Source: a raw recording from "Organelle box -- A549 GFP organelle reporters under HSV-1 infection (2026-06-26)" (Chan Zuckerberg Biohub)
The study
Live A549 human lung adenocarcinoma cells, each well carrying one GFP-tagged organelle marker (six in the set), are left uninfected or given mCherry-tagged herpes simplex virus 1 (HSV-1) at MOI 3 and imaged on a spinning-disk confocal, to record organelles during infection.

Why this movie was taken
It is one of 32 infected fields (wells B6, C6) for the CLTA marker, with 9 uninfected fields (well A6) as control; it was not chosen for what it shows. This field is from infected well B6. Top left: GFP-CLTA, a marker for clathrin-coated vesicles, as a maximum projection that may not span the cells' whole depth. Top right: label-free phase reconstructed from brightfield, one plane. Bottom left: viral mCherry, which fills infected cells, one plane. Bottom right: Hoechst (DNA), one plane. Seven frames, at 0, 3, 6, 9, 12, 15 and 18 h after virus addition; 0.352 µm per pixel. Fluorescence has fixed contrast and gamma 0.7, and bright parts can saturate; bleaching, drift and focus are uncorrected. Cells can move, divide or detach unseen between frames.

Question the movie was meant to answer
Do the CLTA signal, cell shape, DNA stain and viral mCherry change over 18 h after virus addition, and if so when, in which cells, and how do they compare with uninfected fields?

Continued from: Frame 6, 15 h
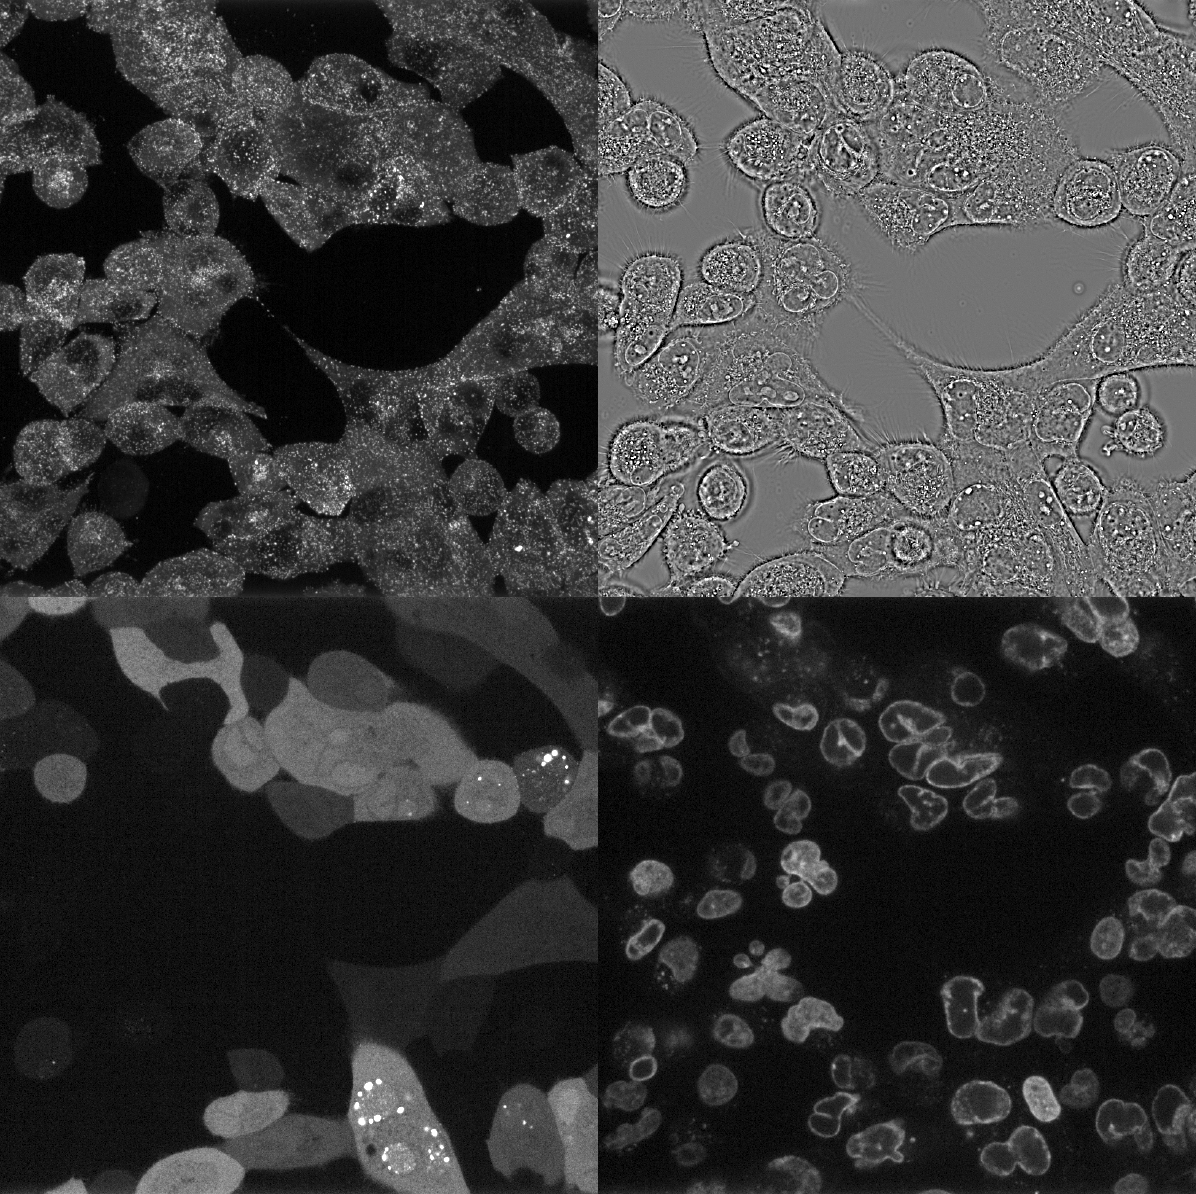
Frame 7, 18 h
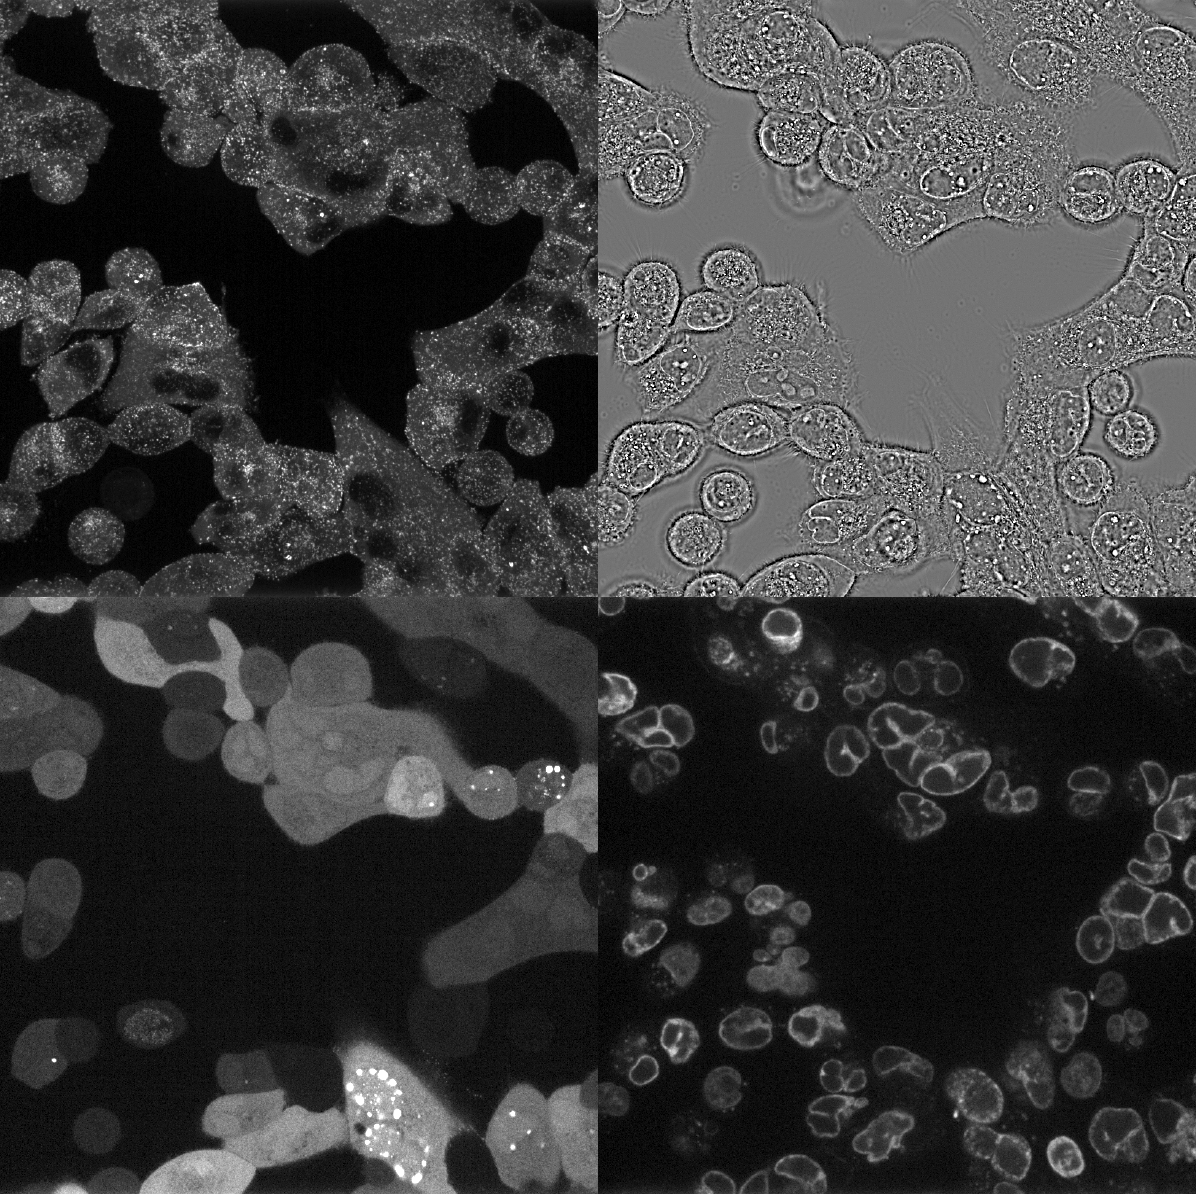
Infection is reaching the cells that had lagged, and nearly four-fifths of nuclei now lie in positive cells. At left-centre, several formerly negative cells now contain mCherry, and one, faintly granular at 15 h, has bright granular signal over a nucleus whose chromatin is pushed to a rim. The broad cell with lobed, textured nuclei remains negative and spread. A neighbour below it shows a new rim and clearing in Hoechst without clear mCherry; chromatin change may precede detectable reporter there, though focus could contribute.

In the large lower cell, mCherry bodies have multiplied or enlarged, still mostly along or over the nuclei and matched by dense granules in phase, while CLTA shows no matching structures. Nuclear or perinuclear aggregates remain likelier than lysosomes or clathrin-coated compartments.

The tether has gone and the stretched cells have pulled back to the right, leaving fine retraction fibres below the hole. The blebbing cell is round and smooth again and now faintly mCherry-positive, so its blebbing did not lead to visible breakup.

Clathrin coats outlast these changes: puncta persist in strongly positive cells, though compact juxtanuclear clusters are down to about a third of their starting density. Uninfected sheets at the same hour are closed, with mostly textured nuclei and intact clusters. Retraction, chromatin displacement and cluster loss therefore accompany infection at the level of the well, though clathrin and chromatin measures are affected by rounding and focus.

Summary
HSV-1 delivers its genome to the nucleus, expresses genes in waves, and builds replication compartments known to displace host chromatin. In these A549 cells viral mCherry was absent at 3 h and barely detectable in three cells at 6 h, two of which had nuclei with DNA-poor clearings. By 9 h about eight to ten cells expressed reporter clearly, and several had hollow nuclei with thin Hoechst rims. From 12 to 18 h reporter rose in most positive cells and appeared in new ones, until nearly four-fifths of nuclei lay in positive cells and rims were common. Delayed first infections or secondary spread could explain this staggering. Meanwhile the sheet lost its cohesion: narrow gaps at 3 h widened by 9 h, a central hole opened by 12 h, and gaps filled about 30% of the field at 18 h. Clathrin-coated puncta, which support endocytosis and sorting at the trans-Golgi and endosomes, persisted throughout, but compact juxtanuclear clusters became scarce from 12 h. The coats therefore outlasted major nuclear reorganization, though static frames cannot show whether traffic still worked.

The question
All four readouts change. mCherry starts at about 6 h, marks a fifth of nuclei at 9 h, two-fifths at 12 h and nearly four-fifths at 18 h; three uninfected fields stay at background. Hoechst rims appear mainly in positive cells, about two-fifths of positive nuclei at 9 h against one in twenty negatives, and are almost absent in uninfected fields. Gaps grow from none to about 30% of the field, while uninfected sheets start sparser and close. Compact CLTA clusters fall to about a third of their starting density, with a similar fall in two other infected fields, one from a second well; three uninfected fields keep theirs. Puncta persist. Retraction and cluster loss thus go with infection of the well. Within this field they are less tied to reporter, since some negative cells round or border gaps, and rounding, depth and focus affect the cluster measure. The controls come from one well that began sparser and with smoother nuclei, so density is a confound.

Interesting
1. The large lower cell concentrates mCherry in its nuclei at 12 h, then carries bright bodies at 15–18 h that mostly line or overlie those nuclei, without matching CLTA structures. Smaller puncta occur in other cells from 9 h. They may be nuclear or perinuclear aggregates of a viral fusion protein; poorly tolerated capsid-protein tags aggregate in nuclei (PMC3432071), but this virus's tag is not stated. The place is fairly clear, the identity is not. Capsid-protein and lamin staining with correlative electron microscopy would test this.

2. At left-centre, a broad cell with lobed, textured nuclei remains negative at 18 h, while a neighbour has rimmed chromatin without clear mCherry. The first may have escaped or restricted infection; in the second, replication may precede detectable reporter. Confidence is moderate for the contrast, low for the causes. ICP4 and ICP8 staining with viral DNA FISH would separate entry, expression and replication.

3. A faint cell and a brighter one, separated by a gap at 9 h, are replaced at 12 h by one evenly labelled multinucleated expanse with several rimmed nuclei, which suggests virus-induced fusion and sharing of viral products. Overlap or an unseen rearrangement are alternatives, and earlier failed divisions could supply some nuclei. Confidence is moderate. Frequent imaging with membrane labels and mixed, differently labelled cells would settle it.

